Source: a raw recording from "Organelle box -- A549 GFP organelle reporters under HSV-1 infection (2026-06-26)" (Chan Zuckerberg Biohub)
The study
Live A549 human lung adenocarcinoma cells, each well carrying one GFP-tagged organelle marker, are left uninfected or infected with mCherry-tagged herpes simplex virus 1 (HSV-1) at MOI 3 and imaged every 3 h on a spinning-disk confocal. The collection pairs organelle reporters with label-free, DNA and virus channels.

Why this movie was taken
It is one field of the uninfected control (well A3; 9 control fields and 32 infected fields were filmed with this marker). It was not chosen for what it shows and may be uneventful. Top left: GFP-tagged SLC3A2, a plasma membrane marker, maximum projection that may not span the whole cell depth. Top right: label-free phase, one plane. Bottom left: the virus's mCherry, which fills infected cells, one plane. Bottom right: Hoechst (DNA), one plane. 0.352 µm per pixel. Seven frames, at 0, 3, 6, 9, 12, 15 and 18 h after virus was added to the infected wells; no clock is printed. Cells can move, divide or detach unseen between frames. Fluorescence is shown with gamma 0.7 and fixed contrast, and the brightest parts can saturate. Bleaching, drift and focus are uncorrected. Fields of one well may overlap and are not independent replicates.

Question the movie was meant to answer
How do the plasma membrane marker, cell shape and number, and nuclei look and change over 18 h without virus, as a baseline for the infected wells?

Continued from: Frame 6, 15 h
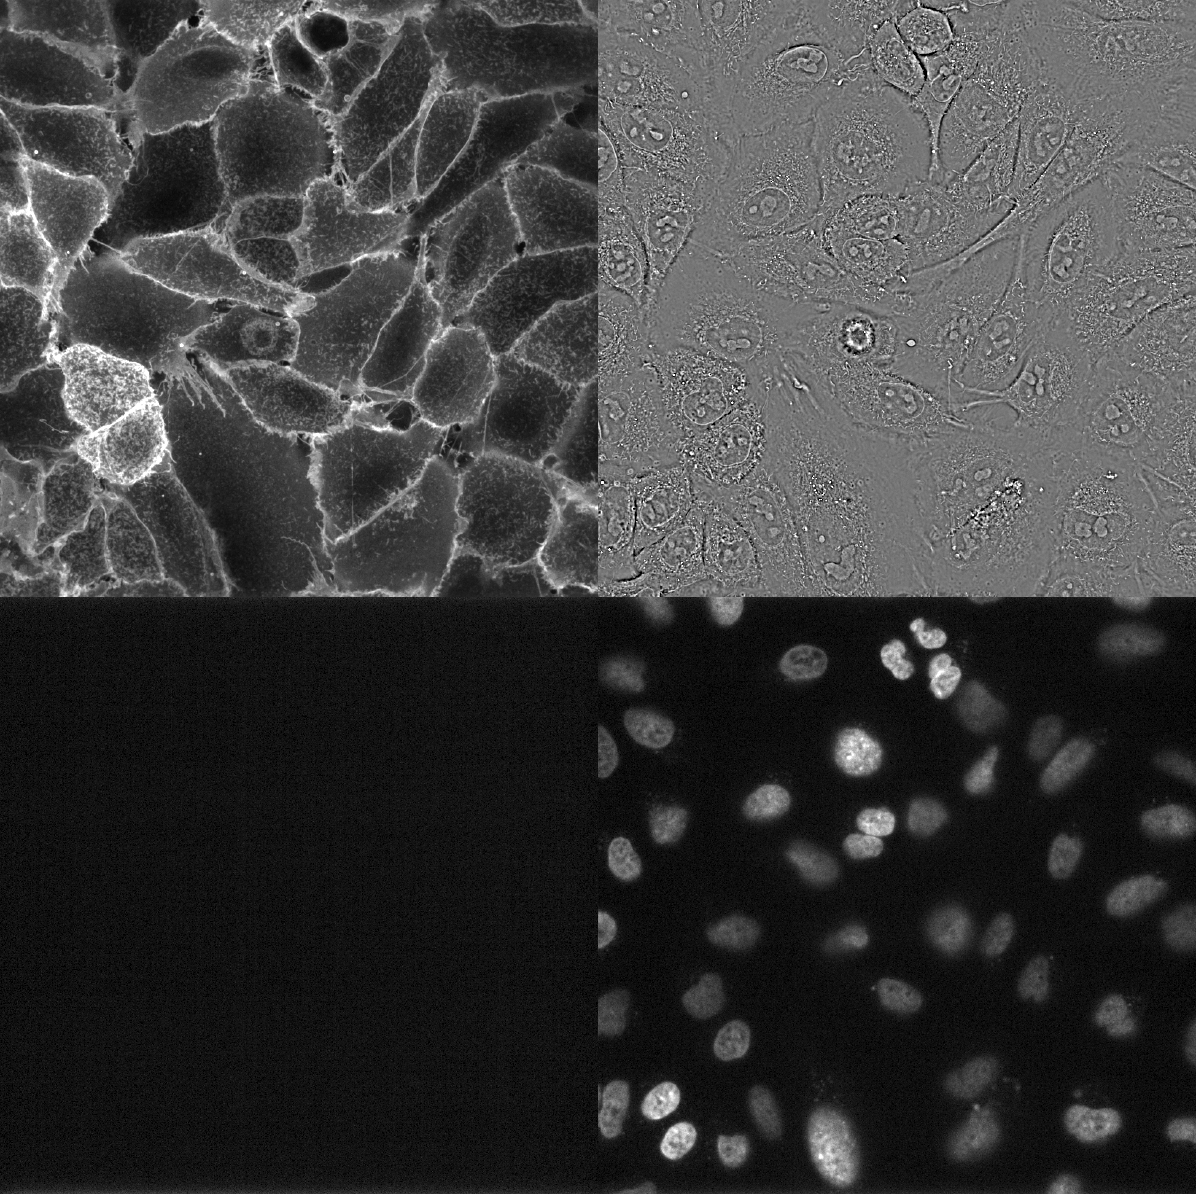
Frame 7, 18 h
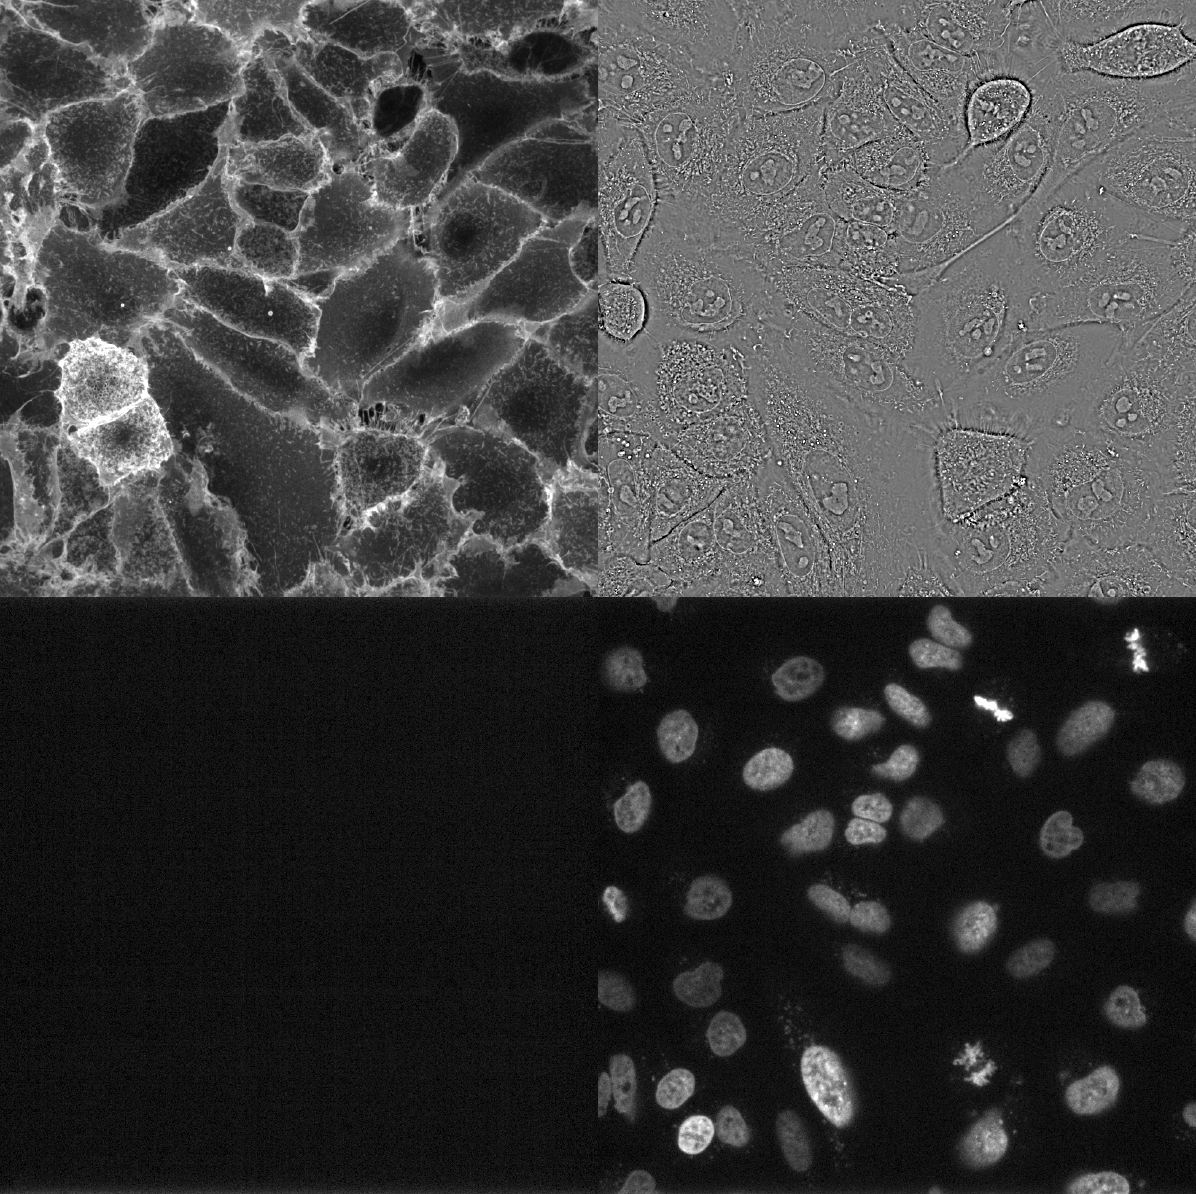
The sheet keeps dividing at 18 h, with three cells in mitosis at different stages. In the lower centre, chromosomes form a branched cluster, fitting prometaphase. That cell has shrunk from a broad polygon into a compact block, leaving probable SLC3A2-rich retraction fibres. At upper right, one cell has an edge-on metaphase plate; its neighbour's plate is ragged, so its chromosomes may still be aligning. Both plates lie roughly across the cell's long axis, the usual arrangement when a spindle aligns with cell length. SLC3A2 covers the prometaphase cell but leaves these two dark inside, as expected if they are taller and rise above the projected range.

In the upper centre, the large, bright round nucleus has gone and smaller nuclei occupy the area, suggesting another division. The lobed nuclei nearby have probably smoothed as interphase resumed. A rounded cell at the left edge has a small, bright nucleus of uncertain stage.

The central dense ball is gone, whether digested, detached or flattened. Where it sat, one SLC3A2 outline holds two touching nuclei with no border visible between them: a binucleate cell, or sisters whose interface the projection does not resolve. Older apoptotic debris still lies along the border below the prometaphase cell. mCherry stays empty, so this baseline includes crowding, mitotic rounding and occasional death.

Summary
Uninfected A549 cells moved, divided and spread from loosely connected islands into a continuous sheet. SLC3A2 follows that remodelling because it marks surface membrane: microvilli-like dots, fibres and contacts where two membranes meet. In phase, bare area fell from about 26% of the field at 0 h to 4% at 9 h and under 1% from 12 h. SLC3A2 alone overstates the early gaps because the first projections missed thin lamellae. One division was evident by 3 h. Two cells were in prometaphase-like mitosis at 6 h, and by 9 h every visible nucleus was in interphase. At 12 h one cell was in probable prophase while several others had just divided; more daughters appeared at 15 h, and three cells were in mitosis at 18 h. Cells entering mitosis drew in their margins while probable retraction fibres kept them attached, and daughters flattened again. In taller cells the SLC3A2 interior darkened, probably because their tops lay above the projected range. Two cells probably died by apoptosis, the first already fragmented at 0 h and the second seen at 12 h. The mCherry channel stayed empty.

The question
The movie answers this clearly for this field, but only partly as a general baseline. Without virus, SLC3A2 stayed at the surface, and its median signal within SLC3A2-positive area stayed nearly flat, with no field-wide loss or gain. Spread cells with gaps between them (0 h) became contacting polygons and elongated cells (9 to 18 h). A rough count of visible nuclei, including partial ones at the edges, rises from about 27 to just under 50, mostly by 12 h, through division and probably migration into view. Most nuclei stayed smooth ovals with nucleoli; exceptions were mitotic chromosomes (6, 12 and 18 h), small or lobed post-mitotic nuclei and apoptotic fragments. Rounding and local brightening therefore need no infection. One field, 3 h gaps and uncorrected focus limit rates and intensities.

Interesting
1. The 3 h daughters stayed together at roughly 2.5 times the field's median SLC3A2 through 18 h, after respreading, and their parent was as bright at 0 h. By contrast, the probable daughters of another bright cell, in prophase at 12 h, were near the median at 15 h. A heritable expression state or reporter copy number could explain the lasting brightness, and folded membrane the transient kind. I am confident of the persistence, not the cause. Sorting bright cells, following their progeny and staining endogenous CD98hc would test it.

2. Fine Hoechst specks surround some nuclei, most clearly a very large nucleus in a broad, dim cell from 12 to 18 h (about 330 µm² at 18 h, nearly twice the typical area). They could be mitochondrial DNA, dye in lysosomes, nuclear fragments or mycoplasma; the large nucleus may be polyploid. The specks are clear, but their identity is uncertain. Mitochondrial, lysosomal and lamin markers, a mycoplasma test and DNA-content measurement would separate these.

3. At 15 h SLC3A2 ringed a dense ball over a nucleus; by 18 h the ball had gone and one outline there held two touching nuclei. The ball lay nearly 60 µm from the 12 h apoptotic cell and lacked clear Hoechst fragments, so it need not be the same body. It could be engulfed, which airway epithelial cells can do to apoptotic cells [PMC7448217], be resting on top, or be a raised part of a cell that was dividing or became binucleate. My confidence is low. Faster full-depth stacks with phosphatidylserine and lysosome reporters would tell.

